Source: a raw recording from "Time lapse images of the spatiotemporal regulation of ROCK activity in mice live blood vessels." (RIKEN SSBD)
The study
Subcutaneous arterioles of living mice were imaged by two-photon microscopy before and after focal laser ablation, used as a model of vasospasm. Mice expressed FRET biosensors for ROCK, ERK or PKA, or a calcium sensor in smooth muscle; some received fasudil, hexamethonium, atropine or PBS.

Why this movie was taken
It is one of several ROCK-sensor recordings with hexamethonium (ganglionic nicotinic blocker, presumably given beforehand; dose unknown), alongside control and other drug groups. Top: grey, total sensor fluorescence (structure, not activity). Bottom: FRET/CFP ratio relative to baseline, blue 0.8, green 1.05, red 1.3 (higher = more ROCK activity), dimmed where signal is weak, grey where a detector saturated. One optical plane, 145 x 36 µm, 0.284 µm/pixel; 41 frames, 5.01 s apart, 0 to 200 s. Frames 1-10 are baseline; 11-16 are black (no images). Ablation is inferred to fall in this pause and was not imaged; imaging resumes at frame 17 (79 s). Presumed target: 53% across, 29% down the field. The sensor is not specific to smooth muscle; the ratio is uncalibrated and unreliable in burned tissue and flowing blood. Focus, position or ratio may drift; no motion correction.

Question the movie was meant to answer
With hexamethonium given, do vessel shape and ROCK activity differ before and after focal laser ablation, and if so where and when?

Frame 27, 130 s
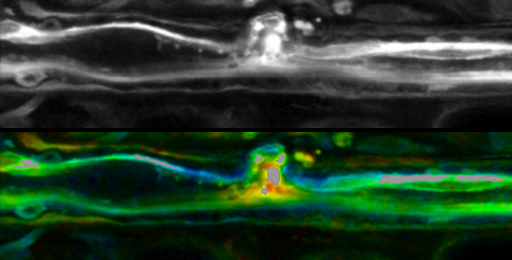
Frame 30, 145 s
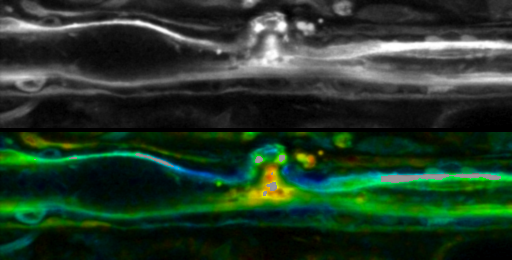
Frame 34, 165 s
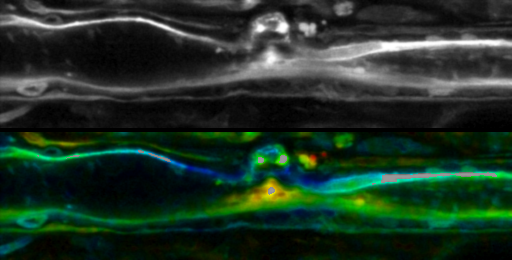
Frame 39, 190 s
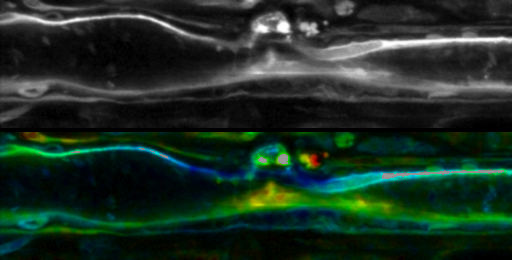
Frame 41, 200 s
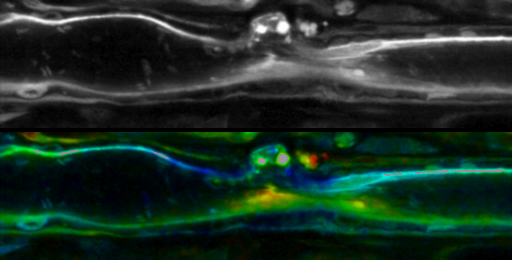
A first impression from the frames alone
The opposite wall stays drawn in as a high-ratio tent while muscle on both sides relaxes. Seen: from 145 s to 200 s the remaining narrowing comes largely from the wall opposite the burn, which forms a tent-shaped peak toward the injury. The highest wall ratio lies on this tent and persists as both lumens dilate and the saturated burn core shrinks. Known: ROCK sustains force by inhibiting myosin phosphatase. Inference: the spasm may have two parts, a fast reversible one along the vessel and a local sustained one where ROCK stays active. Alternatives are burned material bridging the lumen, autofluorescence, or a wall pulled by debris rather than by its own muscle.

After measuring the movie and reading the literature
Wall opposite laser burn stays pulled in
After a laser burn, a small artery reopens along most of its length but the wall facing the burn stays pulled inward; this shape appeared in all six vessels examined, while a clear lasting rise of the sensor signal on that wall appeared in only one, so the signal is not shown to cause the shape.

Said first: the tests that would show cause (separate channels, insensitive sensor, unlabelled burned tissue, late fasudil) cannot be run on these movies, and the tests that could be run do not favour ROCK as what holds the wall in.

Seen. The arteriole is clamped when imaging resumes, then recovers unevenly. Opposite the burn the outer muscle edge goes from 27 px to about 20 px (5.7 um) inward and stalls from about frame 33, while the left flank returns to baseline; the right flank lags, still 6-13 px inward in frames 36-41. The injured-side wall also stays dipped. The tent ratio is 1.13-1.19 against about 0.98-1.06 on most of the wall and does not decay after saturation ends. The first reader's observation holds.

Counts. The facing wall stays further in than the far wall in 6 of 6 vessels: near-minus-far 16.5, 16.5, 10.5, 7, 7 and 5 px. In 10f this is relative, because the vessel ends wider than its single baseline frame. A clear lasting ratio excess is in 1 of 5 measurable vessels: main +0.09, fasudil +0.04, 7f +0.015, control -0.02, 7c -0.08; 7f has an early high patch that fades. With one control and one fasudil vessel, no group comparison is possible.

Against ROCK as the holding force: flank windows as drawn in as the tent read 0.97-1.07; the control tent has no excess; the highest ratio is at or near the foot of a burn column that detaches and settles on the wall; and 10f shows a 1.12-1.16 patch in the lumen with no wall in plane. Against my own reading: inward shift and ratio correlate in the main (0.41) and fasudil (0.60) vessels, the raised zone extends smoothly along the muscle, and the fasudil dose is unknown.

Inferred. A surviving arc of the muscle ring, contracted or anchored at the destroyed segment, best explains the neck (0.5 with burn-local ratio). A pure debris tether is weakened because the wall barely moves after the column detaches, though attachment out of plane is invisible. Smoothing and saturation alone cannot produce the result; oblique sectioning and out-of-plane glow in one optical plane could produce part of both the fuzzy tent and its ratio.

Print. The source paper was not found. The nearest opened paper reports lasting constriction after two-photon capillary injury, remote and without a ROCK readout; modelling shows sustained light-chain phosphorylation can outlast Rho activity. What is left as new is the facing-wall recovery geometry, a modest, descriptive result.

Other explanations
1. Sustained ROCK activity in the facing muscle holds the tent (the reader's inference), about 0.25. For: co-localised, non-decaying ratio in the main movie; positive correlation there. Against: tents of 7 and 10.5 px with excess of only -0.02 (control) and +0.04 (fasudil); in 7f ratio falls from 1.14/1.11 to 1.04/1.05 while part of the bend remains. Fasudil dose and efficacy unknown, so its tent does not exclude ROCK.
2. Real wound response of ROCK or another kinase in facing cells, not what holds the wall, about 0.3, overlapping the best explanation. For: grading with distance from the burn. Against: the same-side wall beside the burn turns low (window falls to 0.91, a check, partly lumen by then); not repeated as a lasting signal in 4 other measurable vessels.
3. Passive debris tether, about 0.25 as a contributor. For: column joins burn and apex. Against: after it detaches (about frames 32-35) the wall stays at 76-78 px; but out-of-plane attachment cannot be seen.
4. Saturation alone, below 0.1: ratio stays high with no saturated pixels.
5. Drift alone, below 0.05: the left flank of the same wall returns while the tent does not.
6. Single optical plane: a fuzzy tent can include obliquely cut neck wall above or below the plane; about 0.3 as a contributor to shape and ratio, not testable without a stack.

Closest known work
Nearest opened: PMC11406265 (passages): two-photon laser injury of single brain capillaries gives sustained constriction of upstream transitional vessels. Same: focal laser injury, lasting constriction. Differs: remote vessels, up to weeks, no ROCK readout, no facing-wall shape. Left as new: the facing-wall geometry of recovery at the injured arteriole itself, with a ROCK-sensor map.
PMC3378528 (opened in passages): model of sustained myosin light-chain phosphorylation although Rho activation is transient. Same: sustained mechanism at spasm sites. Differs: model and cultured-cell data; a held contraction need not show high Rho activity.
PMC11548655 (opened in passages): ROCK FRET sensor, calcium-dependent activation in fibroblasts. Differs: no vessels or wounds.
Not opened, seen in search only: PMC9481242 (optogenetic arteriole constriction), PMC4188025 (arteriole calcium FRET).

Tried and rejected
Saturation as sole cause: rejected. Drift as cause of the tent: rejected. High ratio as an automatic result of constriction: rejected (flanks 0.97-1.07). My earlier wording that other tents lack the signal: narrowed, since fasudil has a small excess (+0.04) and positive correlation. My earlier claim that 7c was unreadable: its wall bend is visible, its ratio partly saturated. Brightest-pixel trace contaminated by the burn, replaced by an outer-edge trace. PBS movie not opened (limit). Display limits: one plane, spatial smoothing, fixed contrast; ratio recovered from hue assuming a linear scale, and the source channels are not available. Smoothing could spread burn signal a few pixels but not 20-30 px along the wall; glow and oblique cutting could.

